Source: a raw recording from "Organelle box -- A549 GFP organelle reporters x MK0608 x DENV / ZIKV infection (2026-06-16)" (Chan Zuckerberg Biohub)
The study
Live A549 human lung adenocarcinoma cells carry one GFP organelle marker and one mCherry virus reporter per well, and are imaged with or without dengue or Zika virus, in the antiviral MK-0608 (described as blocking viral genome replication) or DMSO vehicle.

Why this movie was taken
It is one of 16 fields of the dengue plus 30 µM MK-0608 condition, collected for comparison with dengue plus DMSO and with uninfected cells in either treatment. Top left: GFP-TOMM20 (mitochondrial outer membrane), maximum projection that may not span the cells' depth. Top right: label-free phase, one plane. Bottom left: mCherry pAL40, a dengue infection sensor; from general knowledge, such sensors are ER-anchored and move to the nucleus if cut by viral protease. Bottom right: merge, GFP green, mCherry magenta. Four frames at 0, 6, 12 and 18 h after the first; filming began a few hours after virus addition, dose not given. 0.353 µm per pixel; gamma 0.7, fixed contrast, no bleaching, drift or focus correction. Cells can move, divide or detach unseen between frames.

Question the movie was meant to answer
In dengue-exposed cells given MK-0608, do the sensor's location, the mitochondria or the cells' shape and number change over 18 h, and if so when and in which cells?

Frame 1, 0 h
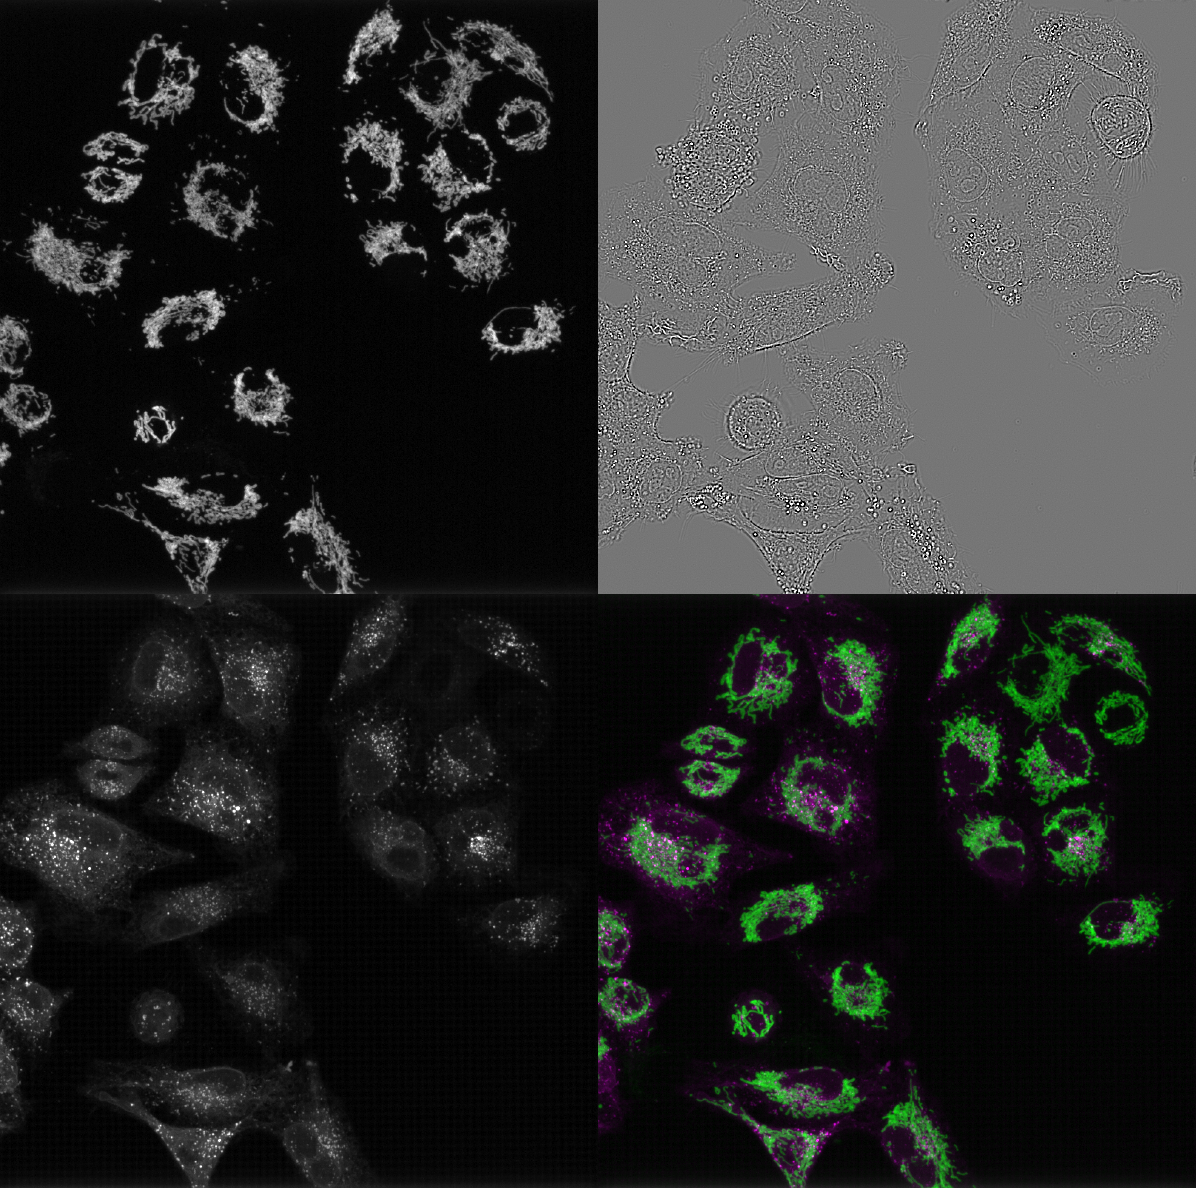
These A549 lung carcinoma cells offer dengue virus the ER membranes on which it translates its genome and builds replication sites. New viral RNA yields more NS2B-NS3 protease, which should cut the ER-anchored sensor and send mCherry into the nucleus. MK-0608 is a nucleoside analogue that, in other work, acts as a triphosphate on the viral polymerase at the onset of RNA synthesis (PMC4862633), so incoming genomes may be translated but should not be amplified. The test is whether sensor, mitochondria and cell number stay stable over 18 h.

A few hours after exposure, the cells show no clear sign of sensor cleavage: mCherry fills the cytoplasm as haze and puncta, most nuclei are darker than or similar to the haze around them, and several are outlined by a faint rim, as expected for sensor in the nuclear envelope, which is continuous with the ER. Uninfected cells from the same experiment look alike. The puncta are probably sensor accumulated in lysosomes or aggregates, and expression varies widely between cells. This state fits blocked replication, but also early infection or no infection.

TOMM20 outlines long, tubular mitochondria gathered around nuclei, with no widespread fragmentation. Most cells are spread and attached. A rounded cell at the upper right, tethered by fine retraction fibres, is probably in mitosis, and the closely apposed, granular pair at the left probably just divided. The small round cell lower down, with few but bright mitochondria, could be dividing or detaching.

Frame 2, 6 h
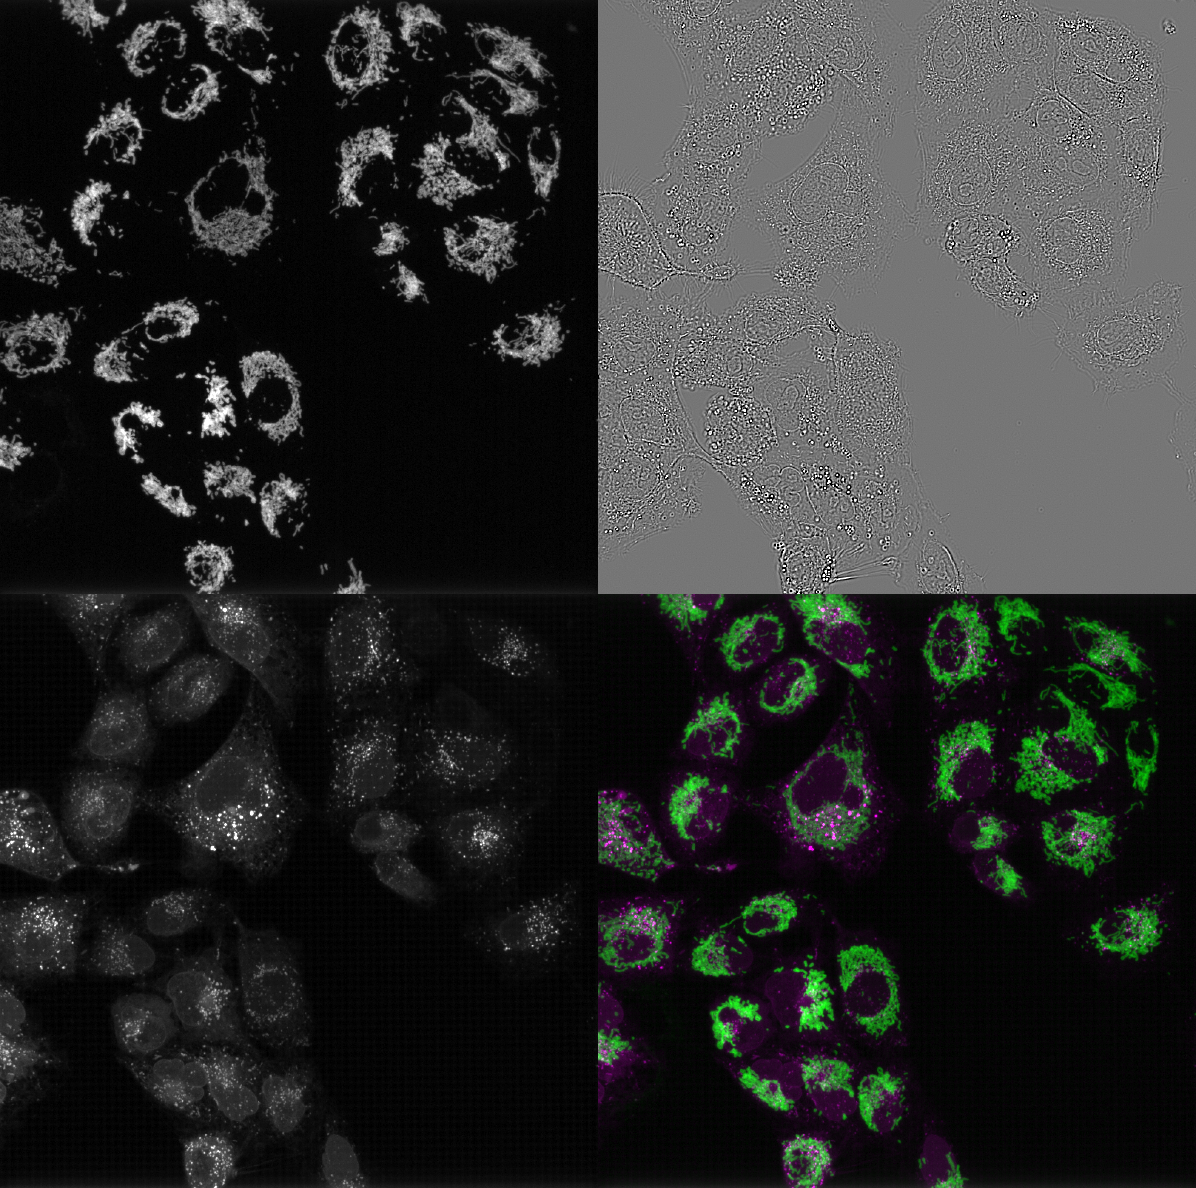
A few cells now hold clearly more mCherry in the nucleus than around it, the first sign of likely sensor cleavage. The lone cell at the bottom edge and one at the left edge have smooth, bright nuclei, whereas the large central cell keeps a darker nucleus among bright puncta. Several nuclei in the crowded lower cluster merely match or modestly exceed their cytoplasm, which some uninfected cells also do, so they are weaker evidence. In other work, dengue began moving a similar ER-anchored sensor into nuclei about 8 h after infection (PMC9640912), so this timing is plausible for viral protease made from incoming or newly copied genomes. In a dengue field without drug many more nuclei are already filled, so cleavage here seems late rather than absent.

The population is still growing: more cells occupy the field, although migration contributes. The rounded upper-right cell has been replaced by two spread, sensor-poor cells, probably its daughters, supporting mitosis. Near where the small round cell lay, two cells share its unusually bright TOMM20, so it probably divided rather than detached. The compact pair near the right-hand group probably also arose by division.

TOMM20 still marks mostly tubular networks. In several lower cells these are packed to one side of the nucleus, perhaps because of crowding or recent division; uninfected cells show similar one-sided networks, and there is no clear widespread fragmentation.

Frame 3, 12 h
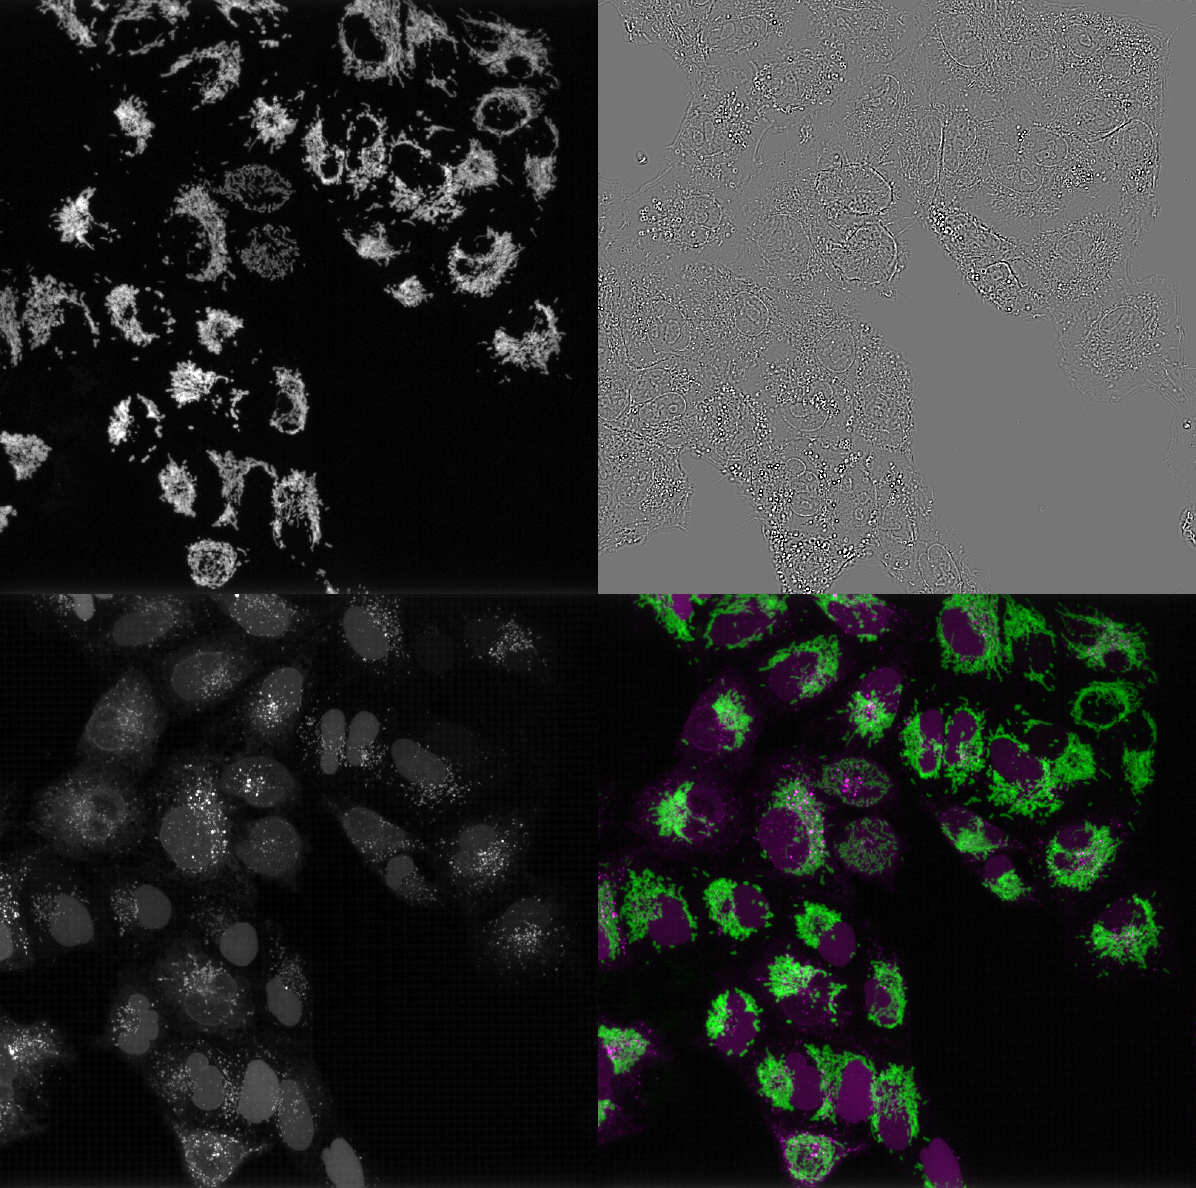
The sensor has now moved into the nucleus in most sensor-expressing cells, strengthening the case that viral protease is freeing it from the ER. Smooth mCherry fills sharply bounded nuclei from the top of the field to the lower cluster, often several times brighter than the surrounding cytoplasm, so overlying uncleaved sensor is a weaker explanation. Two neighbouring cells at the left, probably the sisters from the pair at 0 h, and the outlying cell at the right still keep mostly cytoplasmic haze or puncta. Uninfected cells, with or without MK-0608, show no such widespread shift, so it depends on virus rather than on drug or imaging. Translation of incoming genomes might supply enough protease, but MK-0608 more probably leaves some replication running. In a dengue field without drug almost every nucleus is filled by now, with roughly twice the nuclear signal, which fits slowed infection but rests on single wells.

Cells keep dividing: two rounded neighbours near the centre, with faint, scattered mitochondria, are probably new daughters, and the large central cell is a possible parent. Nuclear signal is too widespread for recent mitosis alone to explain easily.

TOMM20 remains largely tubular, though more networks gather in compact tufts beside the nucleus, as they also do in uninfected cells. Neither general fragmentation nor obvious cell loss accompanies the sensor shift.

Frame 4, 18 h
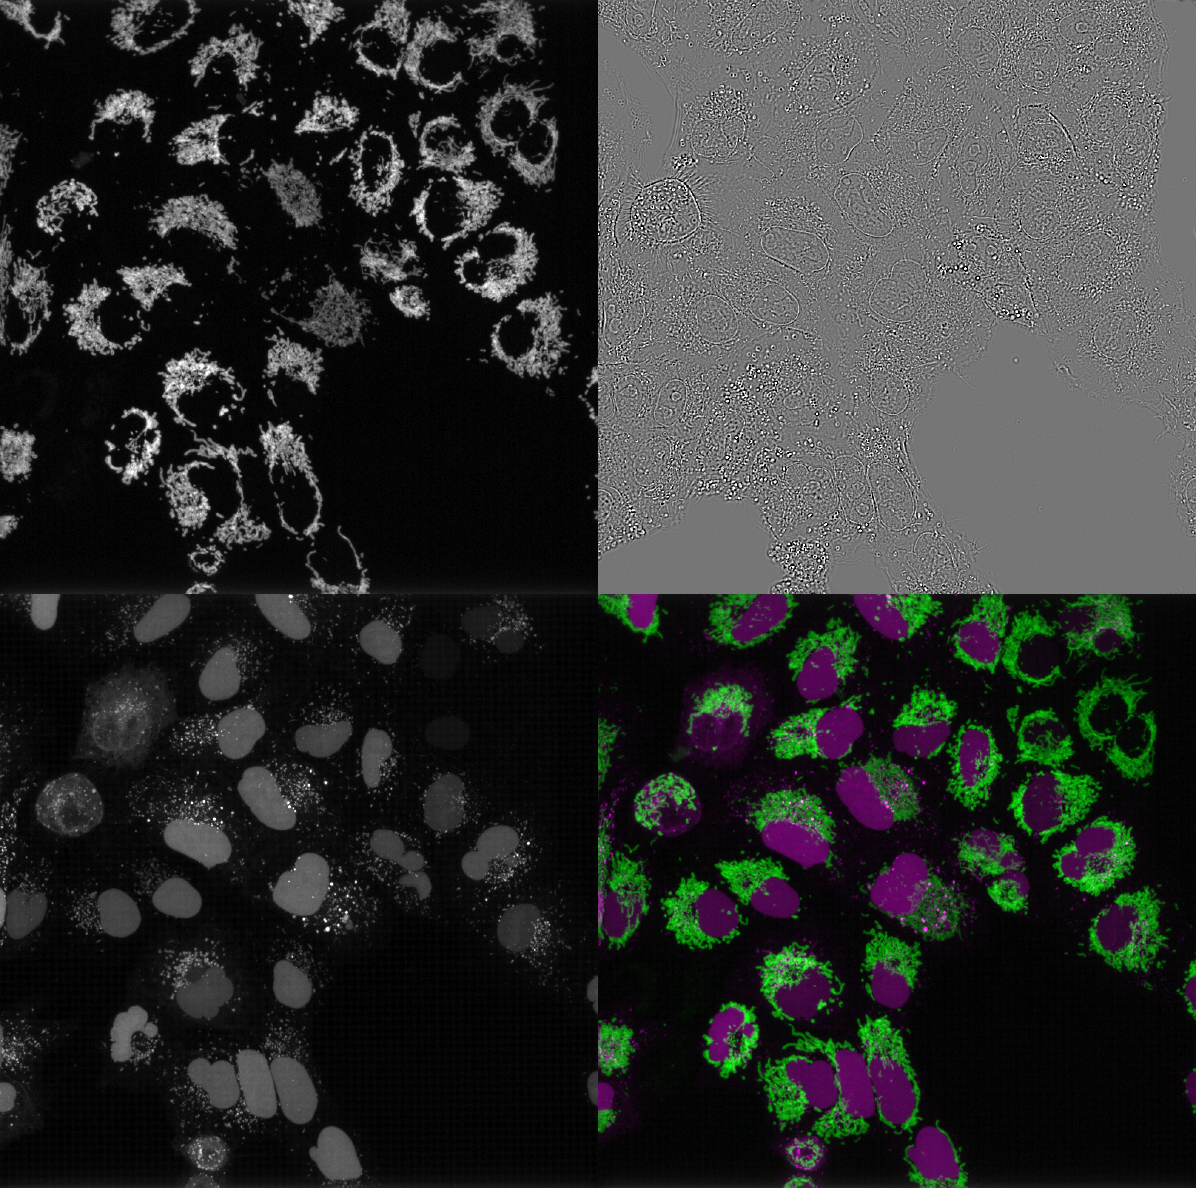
The sensor shift is now nearly complete: almost all sensor-expressing cells, including the formerly cytoplasmic ones at the right, hold smooth nuclear mCherry, about twice as bright as six hours earlier, while cytoplasmic haze has faded and puncta remain. This progression suggests continuing cleavage by viral protease. Uninfected cells, with or without drug, keep their sensor cytoplasmic, so MK-0608 has not prevented this virus-dependent step; nuclear signal only now reaches the level a dengue field without drug had about six hours before, as if infection were slowed. One cell at the upper left still keeps its cytoplasmic haze and may be uninfected or late.

The central daughters have spread, both with bright nuclei and dim TOMM20, supporting division. At the left, a cell has rounded up on retraction fibres, probably for mitosis, so its diffuse mCherry says little about cleavage. It and the hazy upper-left cell are probably the sisters seen at 0 h, now both late to shift.

Some nuclei are lobed, notably a C-shaped one at the lower left with sensor puncta and thin mitochondria in its hollow. Lobing was already present in the lower cluster at 6 and 12 h and also occurs in uninfected cells, so crowding, abnormal division or the cell line itself explains it at least as well as viral membranes; filled nuclei make it easier to see.

TOMM20 remains mostly networked beside the nuclei. The cells have filled much of the central gap. At the bottom edge a spread cell has given way to two small, granular bodies with tubular mitochondria, which could be new daughters or a dying cell.

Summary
Dengue translates its genome on the ER, where its NS2B-NS3 protease should cut the anchored sensor and send mCherry to the nucleus. MK-0608 should stop genome amplification and so limit protease, though not translation of incoming genomes. At 0 h, the A549 cells held the sensor as cytoplasmic haze and puncta, with nuclei mostly no brighter than the haze. By 6 h a few nuclei, clearest at the bottom and left edges, were filled. By 12 h most sensor-expressing cells had smooth nuclear mCherry, and by 18 h almost all did, with nuclear signal roughly doubled again and the haze faded but puncta remaining. Uninfected cells, with or without drug, kept the sensor cytoplasmic, so this sequence fits continuing viral cleavage in different cells at different times. Meanwhile the population grew and cell cover rose from about 69% to 81% of the field, with probable new daughters at 0, 6 and 12 h and a cell rounded, probably for mitosis, at 18 h. Mitochondria stayed largely tubular, often gathering beside the nucleus. At 18 h two small granular bodies at the bottom could be daughters or a dying cell.

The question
The sensor clearly relocates: in a few cells by 6 h, most expressing cells by 12 h, and nearly all by 18 h, including late right-hand cells; one upper-left cell stays mainly cytoplasmic. Mitochondria change little: one-sided networks become more common, but uninfected cells show them too, and there is no general fragmentation. Cell number rises through division and probably migration, and most cells stay attached. Other fields show that the shift needs virus. In a dengue-DMSO field half the measured nuclei were strongly filled by 6 h and almost all by 12 h, so in two MK-0608 fields cleavage lags by roughly six hours but is not stopped. In other work the drug inhibits several flaviviruses, including dengue, at 5–15 µM and works if given before viral RNA synthesis begins (PMC4862633); the time of addition here is not known. With one well per condition, differing cell density or dose could also cause the lag, and the sensor does not measure viral RNA. Six-hour gaps leave single-cell timing and many identities uncertain.

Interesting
1. MK-0608 seems to delay rather than prevent protease activity: nuclear signal at 18 h resembles dengue-DMSO at 12 h. Slow genome amplification or protease from incoming genomes could each do this. I am confident of the lag in these fields, less of its cause. Replicate wells, several drug doses and addition times, and viral RNA counts would test it.

2. Puncta persist while haze fades. Two sensor pools may exist: ER-anchored sensor open to protease, and mCherry held in lysosomes or aggregates. Uninfected cells carry the same puncta, so they do not require virus. This is moderately likely. LAMP1 co-staining and a cleavage-resistant sensor would test it.

3. The two slowest cells at the left are probably sisters from the pair present at 0 h. They may share a late or missed infection, or low susceptibility; one pair with six-hour gaps makes this weak evidence. Imaging every 15–30 minutes to follow lineages, then NS3 staining, would show whether sisters shift together. Lobed nuclei, by contrast, are present by 6 h and in uninfected cells, so they are not a sign of infection here.

